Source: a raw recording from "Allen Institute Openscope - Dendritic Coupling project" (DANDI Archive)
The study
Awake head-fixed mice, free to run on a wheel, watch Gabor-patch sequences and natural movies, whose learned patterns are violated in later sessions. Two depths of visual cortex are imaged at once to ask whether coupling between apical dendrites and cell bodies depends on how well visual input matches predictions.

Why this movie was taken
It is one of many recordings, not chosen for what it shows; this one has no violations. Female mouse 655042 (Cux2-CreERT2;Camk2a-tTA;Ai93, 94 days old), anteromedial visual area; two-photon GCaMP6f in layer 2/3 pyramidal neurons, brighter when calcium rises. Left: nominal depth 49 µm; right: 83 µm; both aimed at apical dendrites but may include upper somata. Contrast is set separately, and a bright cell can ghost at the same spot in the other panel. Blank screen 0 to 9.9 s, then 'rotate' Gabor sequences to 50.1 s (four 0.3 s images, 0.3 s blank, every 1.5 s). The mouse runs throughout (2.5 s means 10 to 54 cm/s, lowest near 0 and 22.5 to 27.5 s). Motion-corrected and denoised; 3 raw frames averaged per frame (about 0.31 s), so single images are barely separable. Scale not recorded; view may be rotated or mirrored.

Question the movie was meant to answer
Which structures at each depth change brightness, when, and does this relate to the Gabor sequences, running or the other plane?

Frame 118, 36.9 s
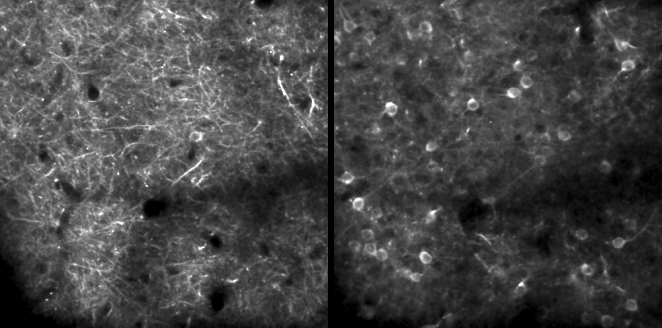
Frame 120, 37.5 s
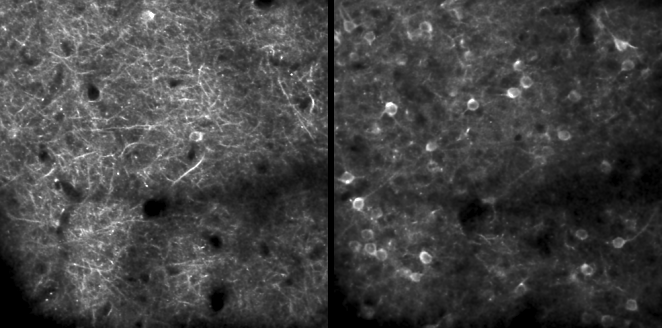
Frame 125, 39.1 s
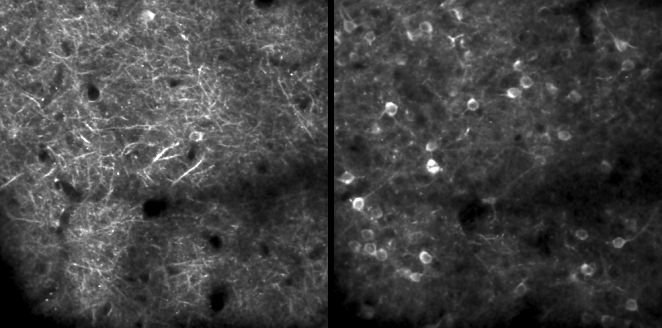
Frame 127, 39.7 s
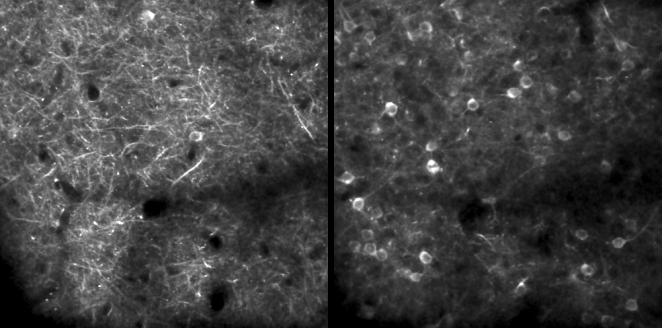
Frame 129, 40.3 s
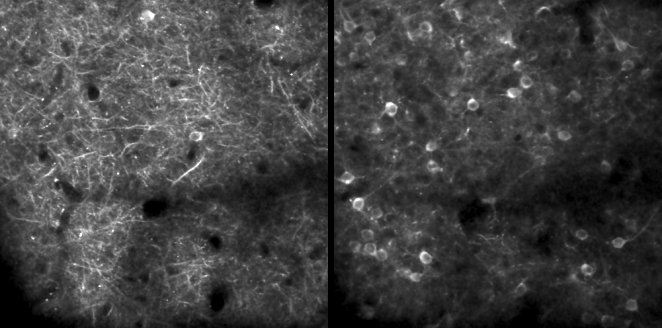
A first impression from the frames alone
A cell silent for 36 s then flares repeatedly late in sequences. Seen: no clear flare before 36 s, then rises at 36.9, 39.7, 45.7, 47.3, 48.9 and 50.1 s, with layer 1 stretches in step in several of them. Most rises fall about 1.0 to 1.4 s into a 1.5 s sequence; some sequences evoke nothing, and the 48.9 s flare lies close to an onset. Inference: it may respond to the last image or the blank, or anticipate the next sequence, and may be gated by a state change. The blank is not a violation, so an anticipatory or offset response in soma and tuft would bear directly on the study. It was picked from many structures, so chance is a real alternative.

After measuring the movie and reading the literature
Silent cell wakes, then fires late in sequences
A nerve cell in a mouse's visual cortex, silent for 36 seconds, flared near the end of 7 of the last 10 repeats of a picture sequence together with branches above it; the timing fits an ordinary response to the last picture or to its disappearance, and the movie cannot show that the cell was anticipating anything.

Tests that would decide the cause (image identity, pupil, the rest of the block, violations) cannot be run here, so mechanism is untested.

What is seen: a small pyramidal neuron in the deeper plane stays flat through 10 s of blank screen and 17 Gabor sequences (0 of 17, rises at most 0.029), then flares in 7 of the last 10, including a small event the first reader missed and excluding three sequences with none. All 7 steepest rises fall 1.2-1.5 s into the cycle (R=0.93, p=0.0005; p=0.0013 without the first and last events). Hand-set onset bins are less convincing (p=0.007, and 0.054 without the first and last). It is the only phase-locked unit of 7 testable here. Multiplying by all 42 units tested in five Gabor movies leaves about 0.02 for the better test, so chance is not excluded.

Five layer 1 stretches and three dendrite pieces near the soma follow it at r=0.84-0.93. There is no crosstalk image and no drift. That they are one neuron's branches is inferred; unit-like activity of soma and tuft is known from layer 5 cells.

Timing: fitted onsets are 1.19-1.40 s, or 1.04-1.24 s if stamps are bin centres; the small event fits later. Fitted first responses to Gabor onset in other movies range from about 0.1 to 0.7 s, often 0.42-0.48 s. The fourth image and the start of grey therefore fit equally well. Frame averaging and denoising forbid finer claims. Anticipation is neither needed nor tested. The nearest paper opened (PMC10849505) already describes element-selective, grey-responsive and pre-sequence ramping cells in V1.

The sudden start is shared: 22 of 147 groups have their first event at 36.2-37.2 s, against a median of 2 in such windows. A change of state is the likely reading, but its cause is unknown. Running slows then, yet a slower spell at 22.5-27.5 s left this cell silent. Random orientation per sequence, as in the forerunner study, may explain skipped sequences but hardly 17 silent ones in a row (1.4e-4), unless the 'rotate' block orders orientations.

Against a fixed sequence-end cell: four days later the same layer 1 field is recognisable, and four of the five putative stretches co-fire, but on a blank screen too and hardly during sequences. The block differs and the soma is out of view. No late-starting, late-phase unit appeared in 4 other Gabor movies.

Conclusion: observation confirmed for one cell; late phase moderately supported; shared start supported; offset, fourth image or anticipation undecidable. A good-looking example of a known kind.

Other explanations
1. Chance phase in a hand-picked cell: about 15%. For: selected from many; weaker onset-bin test (0.054 at worst); branches are one unit and add no independent evidence; blank-screen firing 4 days later. Against: p=0.0005, and x42 units tested in five Gabor movies gives about 0.02 (my product of); p=0.0013 without first and last events.
2. Offset or grey response: about 30% overall. For: 0.1 s latency fits. No direct test.
3. Fourth-image response at about 0.4 s apparent latency: about 35% overall. For: common latency in other movies. No direct test.
4. Anticipation of the next sequence: about 8%. Against: onsets lead the next sequence by 0.1-0.3 s (or 0.26-0.46 s), with no slow ramp seen; for: the small 43 s event fits near the next onset. No omission to test it.
5. Orientation gating alone: forerunner study drew mean orientation at random per sequence, so it can explain skipped sequences. Random placement of 7 responses in 27 sequences puts all in the last 10 with p=1.4e-4 (hypothesis formed after seeing the data). Not excluded if 'rotate' means ordered runs; its definition was not found.
6. Running: 22 and 16 cm/s at 35-40 s, but 12 and 11 cm/s at 22.5-27.5 s gave none (max 0.19 against 0.71). Slowing alone does not suffice. Pupil-linked arousal untested.
7. Motion, focus or crosstalk: under 3%.

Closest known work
Nearest: PMC10849505 (opened by passages): V1 layer 2/3, ABCD sequences with grey gaps. Same: cells selective for one element, 'gray responsive' cells, a subpopulation active about 300 ms after grey onset and another ramping before the next sequence, the ramp already present before training. Differs: V1, 250 ms gratings, 800 ms grey, no dendrites, no abrupt start. Left as new: only one AM example with branches in two planes and an abrupt start.
PMC10192216, PMC10860604 (opened by passages): same kind of sequences, mean orientation random per sequence; averaged traces.
PMC6974354 (opened by passages): soma, trunk and tuft events strongly coupled; layer 5, V1, identified cells.
PMC8397750 (opened by passages): timed episodes with unstable gain; across weeks, natural movies.
PMC9481246 (not opened; abstract): behavioural state contributes to changing responses.

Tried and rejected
Motion or focus change at 36 s (none); crosstalk (none); slow running as sole gate (rejected); duplicate frames, saturation. A looser grouping put this cell's pieces in with other cells (49-member cluster) and found no unit at p<0.05 in this movie; grouping at r>0.8 isolates it. Raw structure counts (79 of 338 starting together) were replaced by group counts (22 of 147) because they count pieces of the same cells. Summed brightening peaks late in the cycle (1.2-1.5 s) here and in rec_15984694 but not in the same way in the other Gabor movies, so no general rule. The reader's circular shift only rotates phase and cannot test concentration at a fixed period; jittered times were used. 
Could processing produce it? Shrinking and fixed contrast cannot create a new flare. Averaging 3 raw frames (0.315 s) and the authors' denoising can blur onset by a bin, so timing finer than about 0.3 s is unsafe; the jitter test uses the same bins, so binning alone does not create the phase lock. Excerpting matters: '36 s silence' is only within this 50 s clip of a session of over an hour.

